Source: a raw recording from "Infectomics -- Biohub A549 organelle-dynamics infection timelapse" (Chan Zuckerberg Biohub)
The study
Live A549 human lung adenocarcinoma cells carrying fluorescent reporters are filmed in 3D on Mantis, a label-free and light-sheet microscope, to follow organelles with and without flavivirus infection. With this marker there are 4 uninfected fields and 16 Zika fields (MOI 5, well B2). Fields of one well can overlap, so they are not independent replicates.

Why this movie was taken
It is a control, with no virus or vehicle added. Left, fluorescence: green is SEC61B (endoplasmic reticulum), inferred because the archive labels every well G3BP1; magenta is pAL17, a viral infection reporter. From general knowledge, not the record, such sensors are anchored in the ER and move into the nucleus once the viral protease cuts them. Right, label-free phase of the same field, one plane. 67 frames, 30 min apart, 3 to 36 h after the other wells were infected; 0.227 µm per pixel. Frame 5 is empty (black). Fluorescence is a projection that may not span the whole cell depth, at gamma 0.7 and fixed contrast; bright parts can saturate. Bleaching, drift and focus are uncorrected. The recording was not chosen for any event.

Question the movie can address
Without virus, how do cell shape, number, the ER signal and the reporter's brightness and location behave over 33 h?

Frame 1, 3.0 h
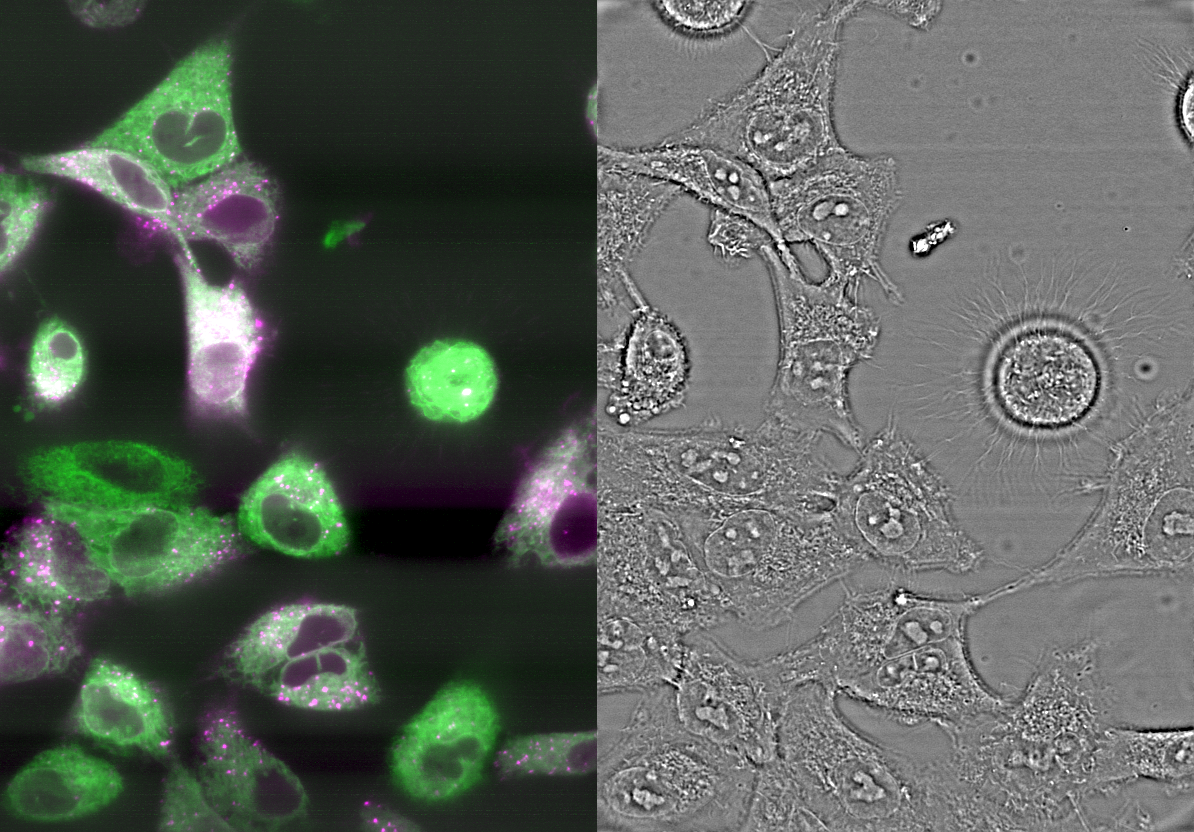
These are A549 lung carcinoma cells, an epithelial line that spreads, crawls and divides on the substrate. SEC61B, a subunit of the ER translocon, marks the membrane network where secretory and membrane proteins are made, and which is continuous with the nuclear envelope. Flaviviruses remodel this membrane for replication. The pAL17 reporter is probably ER-anchored until viral protease frees it to enter the nucleus, as in a published sensor of this design (PMC9640912), so this virus-free well tests how far cells and reporter change on their own.

Most cells are spread and in interphase: SEC61B fills the cytoplasm and rims the nuclei, whose prominent nucleoli show in phase. The top cell has a lobed nucleus with an ER-lined fold, and a lower body appears to hold two nuclei with an ER line between them, from incomplete cytokinesis, a very deep fold, or two tightly apposed cells. One isolated cell has rounded up on radiating retraction fibres, with SEC61B throughout and no clear nucleus. It is probably in mitosis, though detachment or death is possible.

Reporter level varies widely between cells, probably reflecting unequal expression. It appears as a reticular haze overlapping the ER and as puncta, perhaps endolysosomes or aggregates. Several nuclei already carry reporter signal. In one upper cell it is diffuse and plain, about 0.6 of the surrounding cytoplasm where SEC61B is nearly absent, so overlying ER cannot explain it. Nuclear signal alone therefore cannot indicate infection; in fainter nuclei out-of-focus cytoplasm may contribute.

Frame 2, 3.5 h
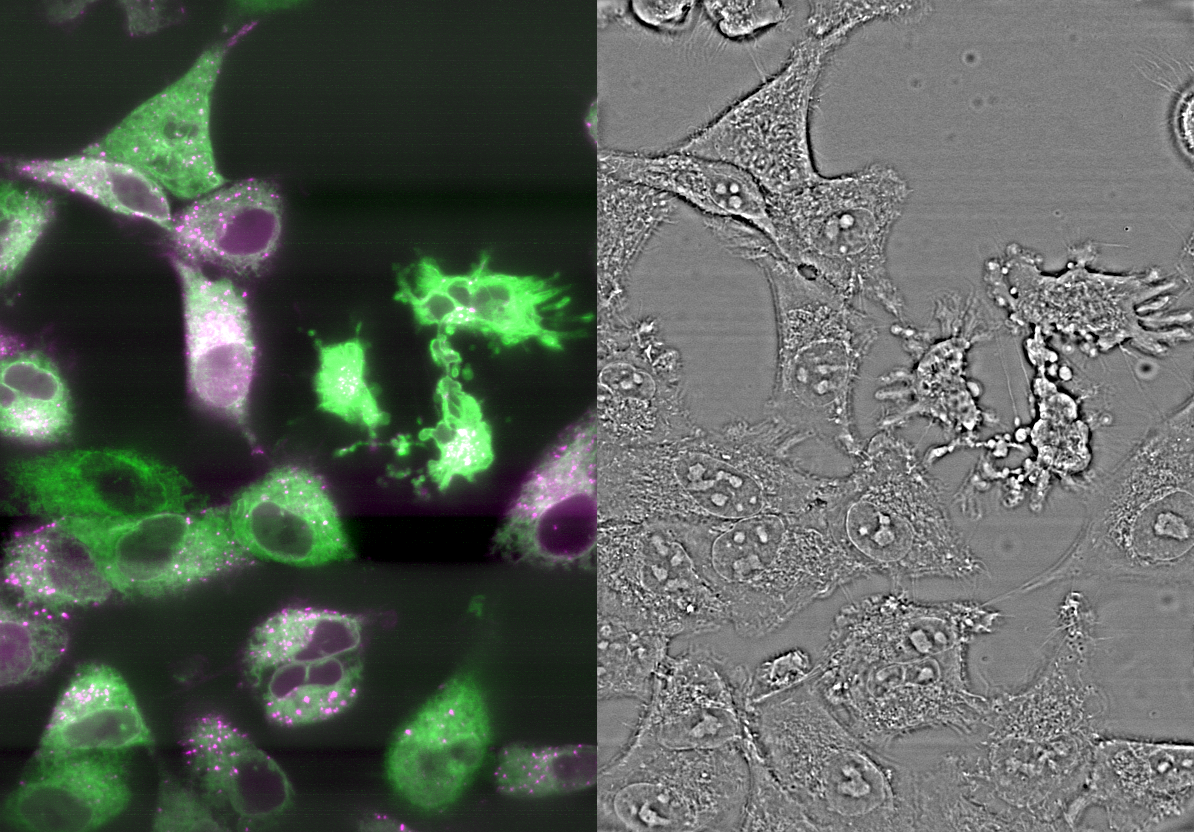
The isolated round cell has split into three SEC61B-filled bodies, so mitosis now looks more likely than detachment. Three products point to a multipolar division, probably from extra spindle poles, which A549 and other cancer lines sometimes form. Thin, beaded strands still link some bodies, and all are blebbing and extending finger-like protrusions, perhaps along the old retraction fibres. Several SEC61B-rimmed compartments in the upper body suggest that ER has rebuilt envelopes around separate chromosome groups. Those along the strands could be micronuclei or just blebs, with no DNA label to tell. Apoptotic fragmentation remains possible; respreading or shrinkage would decide.

At the top edge, one rounded cell has become two, consistent with an ordinary division. The spread cell below it has lost its clear lobed nuclear outline and nucleoli, perhaps through nuclear envelope breakdown at mitotic entry, although a focus change could do this.

Neighbouring interphase cells keep their reporter puncta and uneven nuclear signal, with no general nuclear shift.

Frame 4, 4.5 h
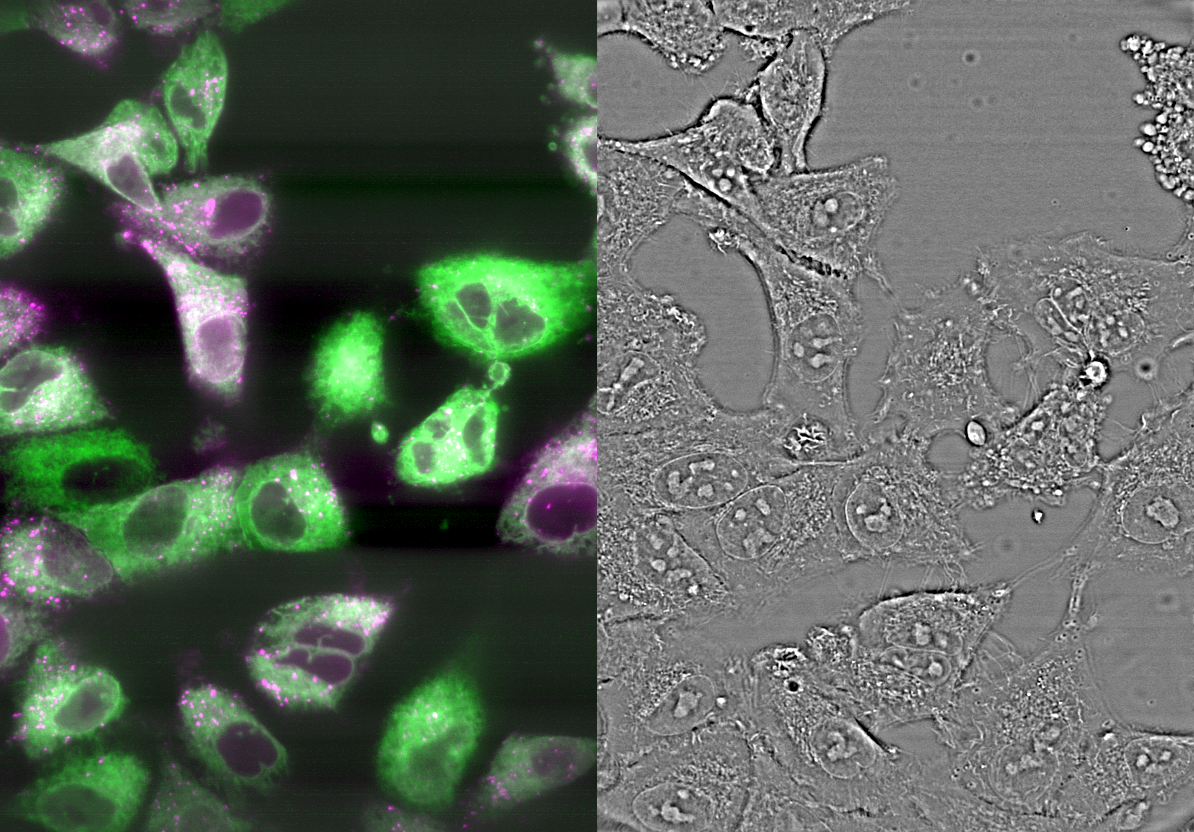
The three products of the abnormal division have flattened and respread within an hour, so viable multipolar division now fits much better than apoptotic fragmentation. They have inherited unequal nuclear material: SEC61B outlines two large nuclei or lobes in the upper cell and several smaller compartments in the lower one, while the left cell shows no clear nucleus in either channel and may be an anucleate cytoplast. Most of the beaded strand is gone, through retraction or breakage, leaving a SEC61B-rimmed body between the upper and lower cells; whether it contains DNA is unknown.

The spread cell near the top did enter mitosis. It rounded by 4.0 h, with SEC61B excluded from its centre, as expected around spindle and chromosomes, and by 4.5 h had become two cells with nuclear outlines re-forming. At the right edge, another round cell also split, and its daughters are blebbing, common as the cortex relaxes after mitosis.

Reporter puncta and uneven nuclear haze persist through these divisions without a general nuclear shift.

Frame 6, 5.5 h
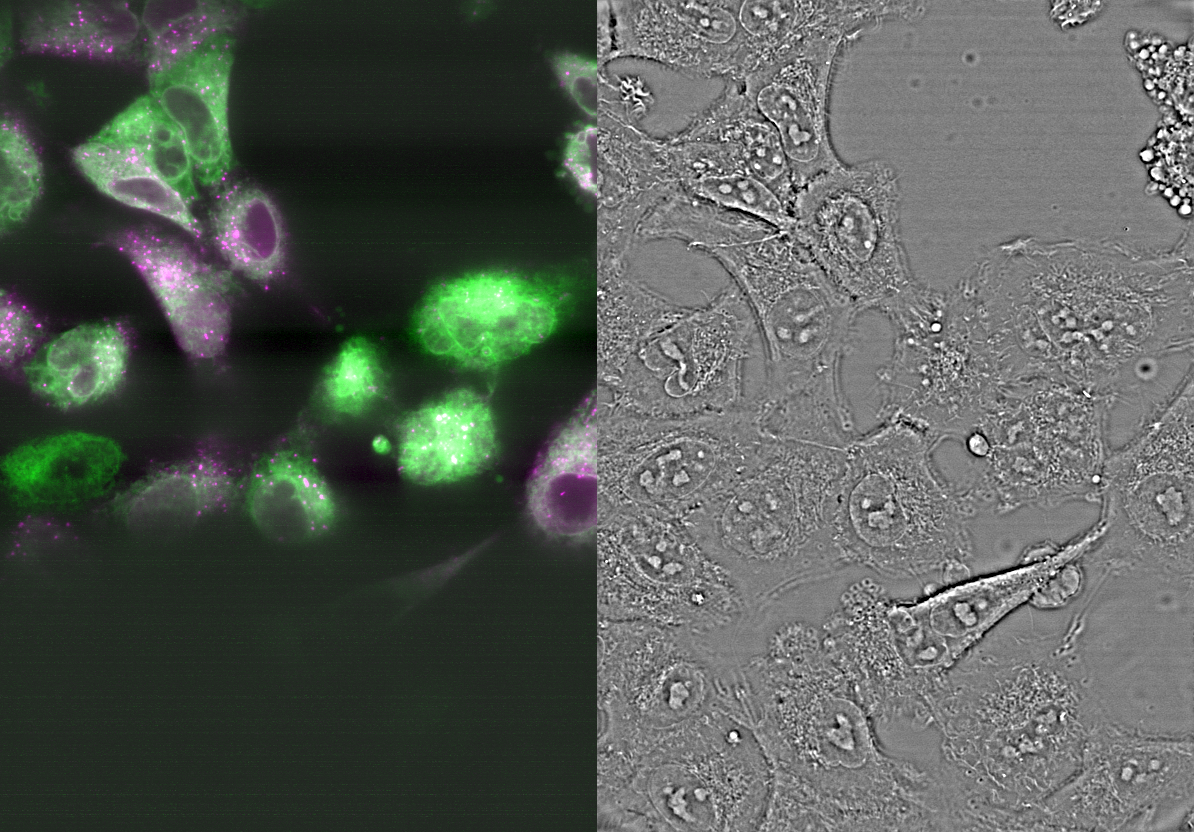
The cells continue to divide, respread and move. Phase shows the lower cells intact, with nuclei and nucleoli, so their lost SEC61B and reporter signals reflect failed fluorescence coverage, not ER loss or death.

The upper and lower multipolar products have flattened further, and the upper has several separate nucleolar clusters in phase, supporting the idea that it re-formed multiple nuclei or lobes. The left product still shows no clear nucleus, strengthening the anucleate-cytoplast reading. Its SEC61B covers about 40% less area than at 4.5 h, but phase still shows it spread and SEC61B elsewhere in the upper field has also shrunk, so lost depth may explain much of this apparent contraction. The SEC61B-rimmed body between the other two is no longer there; its fate is unclear.

Near the top, the ordinary division's daughters have spread, with nucleoli back in phase. One has several rounded SEC61B-lined compartments, either lobes or separate nuclei. At the right edge, the daughters are still blebbing, so their cortex is slow to settle, or they are stressed.

The lower body with two nuclei has pulled into a narrow wedge pointing toward a neighbour, probably by actomyosin contraction and rear retraction. Where fluorescence remains, the reporter stays punctate without a general nuclear shift.

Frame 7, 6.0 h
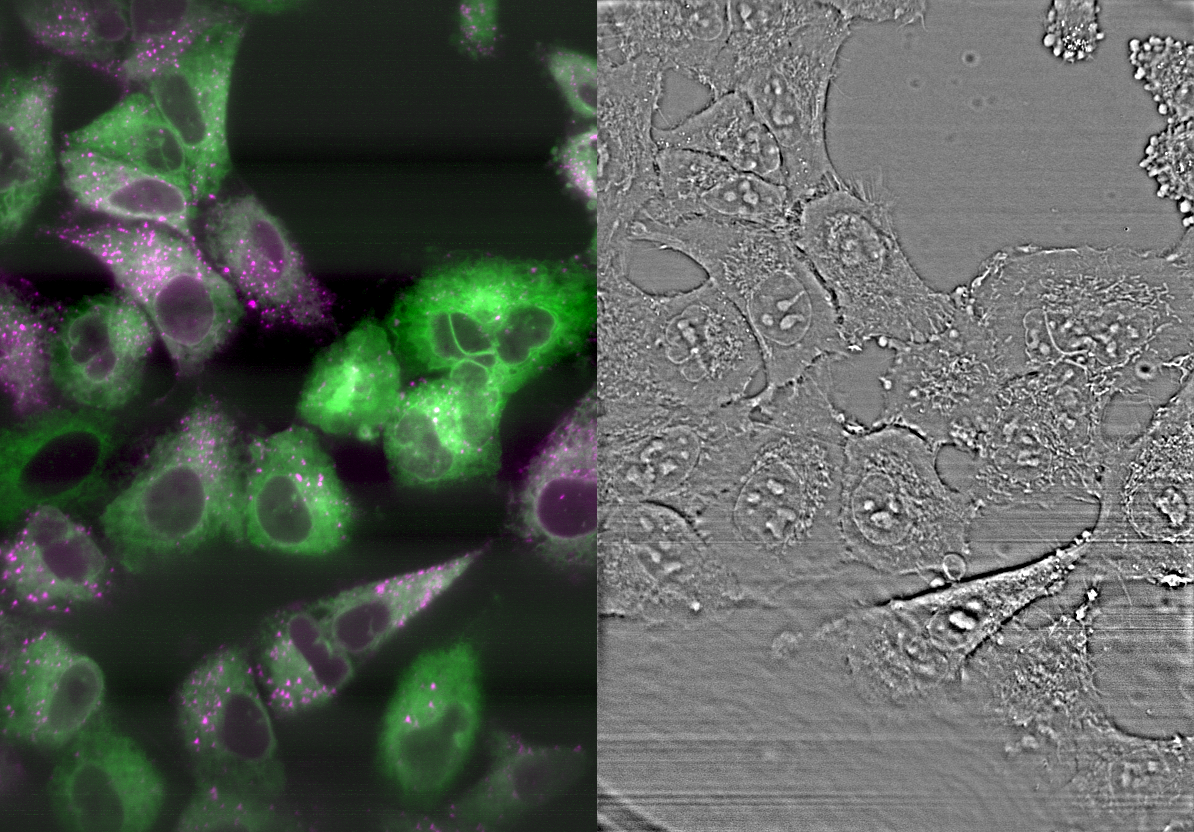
The multipolar products are still alive and spreading. The upper one now has two large SEC61B-rimmed nuclei or lobes split by a cleft lined with ER membrane, and the lower one has a large, irregular nucleus with at least one smaller compartment. Their sudden clarity probably owes as much to better fluorescence coverage and focus as to continued flattening. The left product is broad again in SEC61B, through real respreading, restored depth or both, and a dense SEC61B streak fills its centre with no nuclear void. This strengthens the cytoplast reading: the actin cortex and ER probably still work without a nucleus, at least for now.

The restored SEC61B signal confirms the lower cells' ER was never lost; phase has now failed there instead. In the wedge-shaped body, ER-containing cytoplasm separates an oval nucleus from a kinked one, so these are two nuclei rather than one folded nucleus. One binucleate cell and two tightly overlapping cells both remain possible. Its broad end has begun to respread.

The right-edge daughters keep blebbing, and another blebbing cell protrudes from the top. The reporter remains largely punctate and cytoplasmic, with uneven nuclear haze that is clearest in the same upper cell as at 3.0 h.

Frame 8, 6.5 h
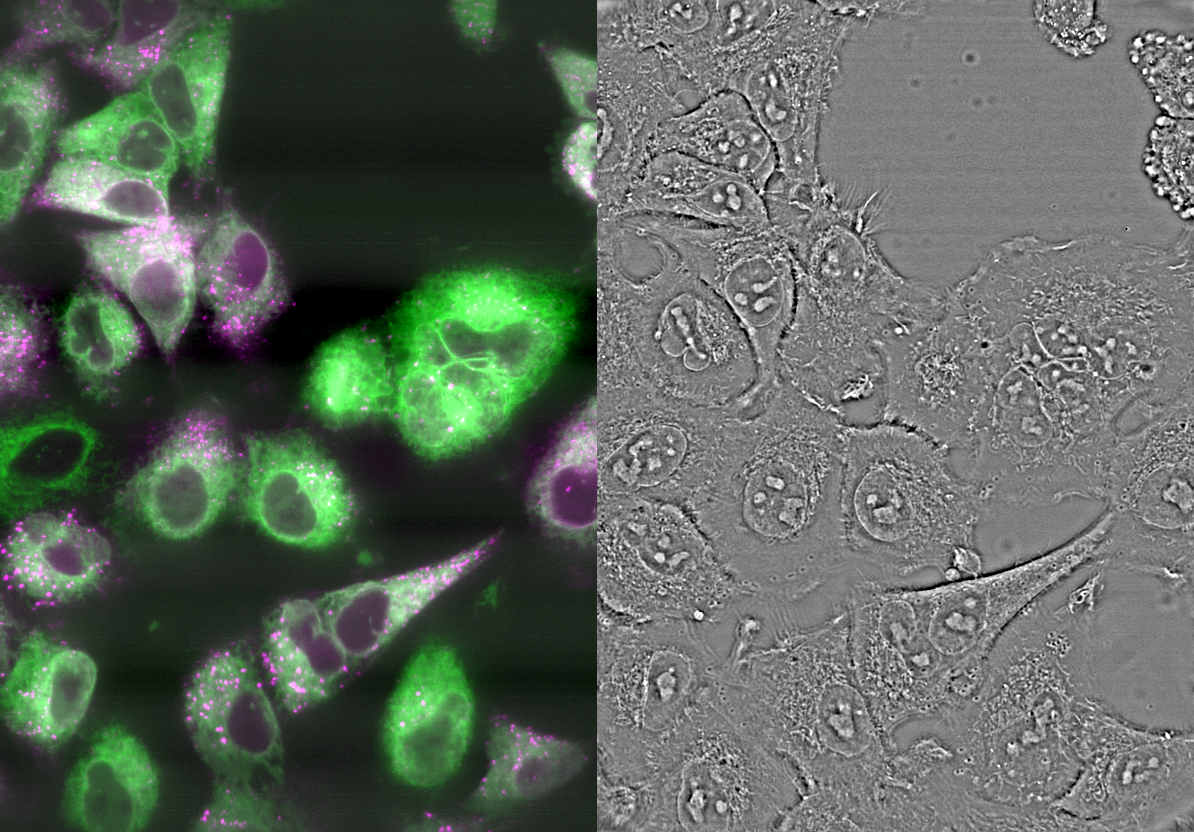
The upper and lower multipolar products may be merging back into one cell. At 6.0 h a notch still separated them; now their SEC61B-filled cytoplasm looks continuous, and phase shows several nuclei or lobes with nucleoli crowded together, with thin ER-lined clefts between them. A persistent cytoplasmic bridge could have let the cleavage regress; in other human cell lines cytokinesis regression is a known route to multinucleate cells (PMC4891019). Tight overlap remains possible without a membrane marker. The left product stays separate except for fine connecting strands, still spread with its central SEC61B mass and no nucleus.

The wedge-shaped body's two nuclei each show nucleoli in phase, confirming two interphase nuclei but not whether they share one cytoplasm. Many cells look narrower by SEC61B yet stay broad in phase, so thin peripheral ER has probably dropped out of the projection.

The upper cell whose nucleus carried clear, diffuse reporter at 3.0 h still does, while its puncta remain cytoplasmic. Its nuclear level has changed little since then, about 0.6-0.8 of the surrounding cytoplasm, so without virus this is a standing background, probably leakage or uncleaved sensor, rather than a new shift. The right-edge daughters still bleb.

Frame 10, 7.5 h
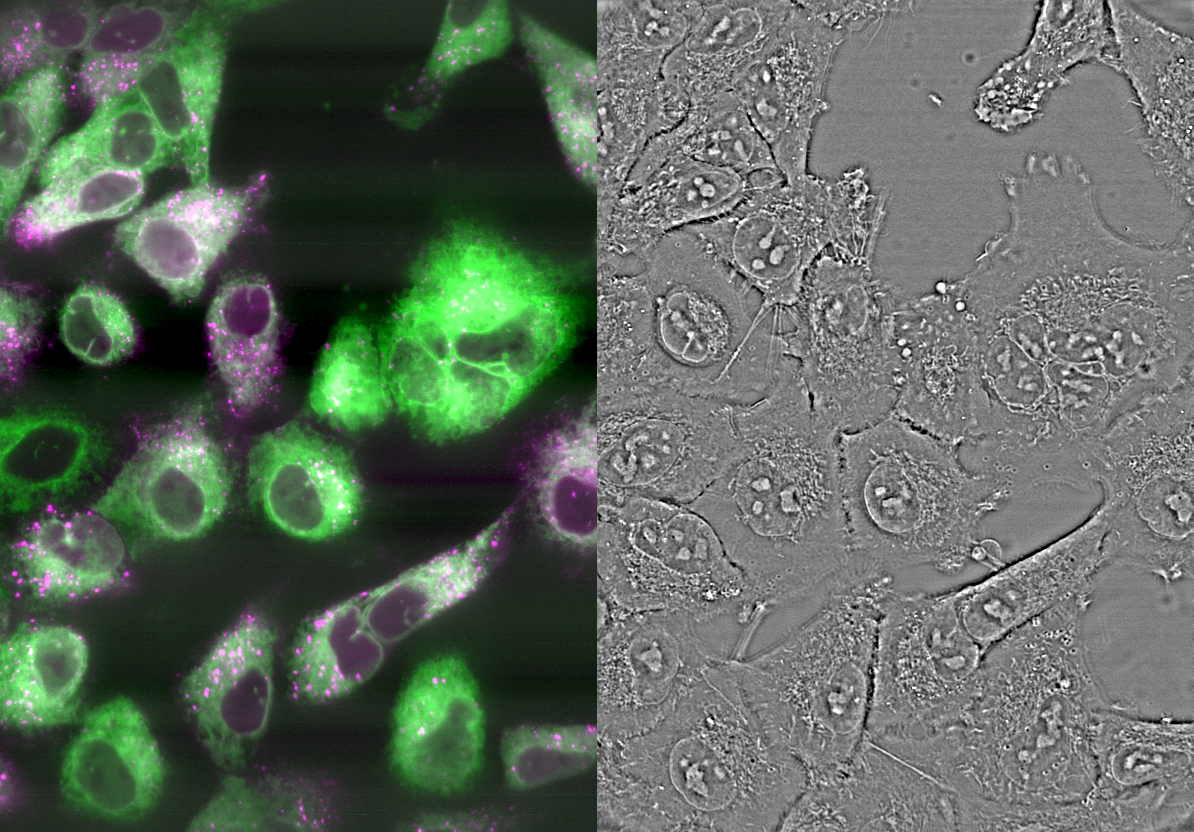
The right-edge daughters have stopped blebbing: by 7.5 h a broad cell with a smooth margin lies there, so their cortex was slow to settle rather than the cells dying. The blebbing cell at the top is also pushing a rough-surfaced front into the open space.

The upper and lower multipolar products still share continuous SEC61B signal, with ER-lined clefts between crowded nuclei or lobes, favouring cytokinesis failure. Together they sent a ruffling sheet into the cell-free gap by 7.0 h; its front then drew back partly, leaving concave sides, but ER-filled cytoplasm has advanced behind it. A thin gap still separates the nucleus-free left product.

A reporter-rich upper cell reversed polarity, probably by rear contraction: it pulled in its tail, leaving retraction fibres, then extended toward the gap. Its neighbour moved the opposite way, keeping diffuse nuclear reporter and cytoplasmic puncta. Elsewhere there is no general nuclear shift.

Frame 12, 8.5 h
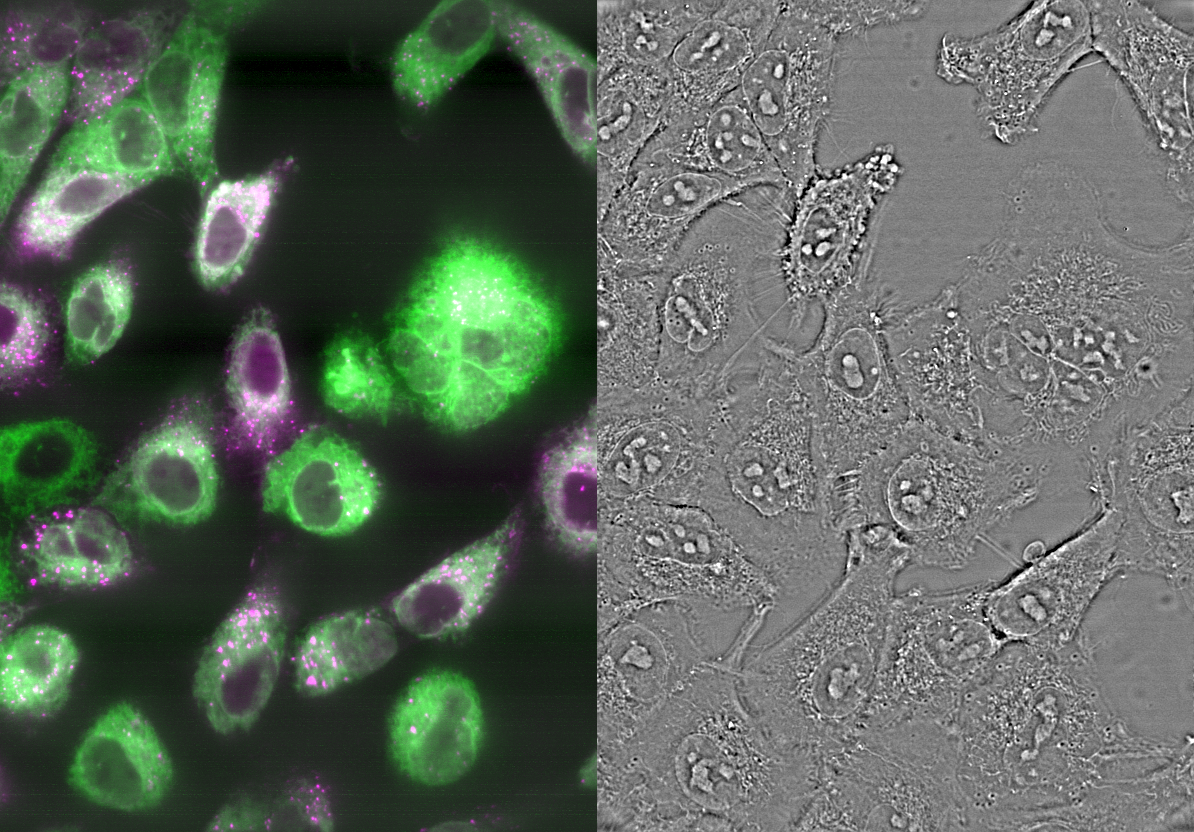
The wedge-shaped body is now separating into two, each with one nucleus. At 7.5 h their ER still met along a line; by 8.5 h a SEC61B-free gap divides them and a dark border lies between them in phase. They were therefore probably two tightly overlapping cells, or sisters finishing a late separation, rather than one binucleate cell.

The reporter-rich upper cell contracted sharply by 8.0 h, leaving retraction fibres and a blebbing margin, then elongated toward the gap. Its nuclear rim and nucleoli persist, so this is probably contractile, bleb-rich migration rather than mitosis. Its brighter SEC61B and reporter probably reflect thicker cytoplasm, not new synthesis. The cell at the top has flattened its rough front into a broad, two-pointed protrusion.

The multipolar product keeps its crowded nuclei under a thin, smoother-edged sheet, while the nucleus-free product's ER has drawn in around its central mass. Nuclear reporter in the central migrating cell persists without spreading generally.

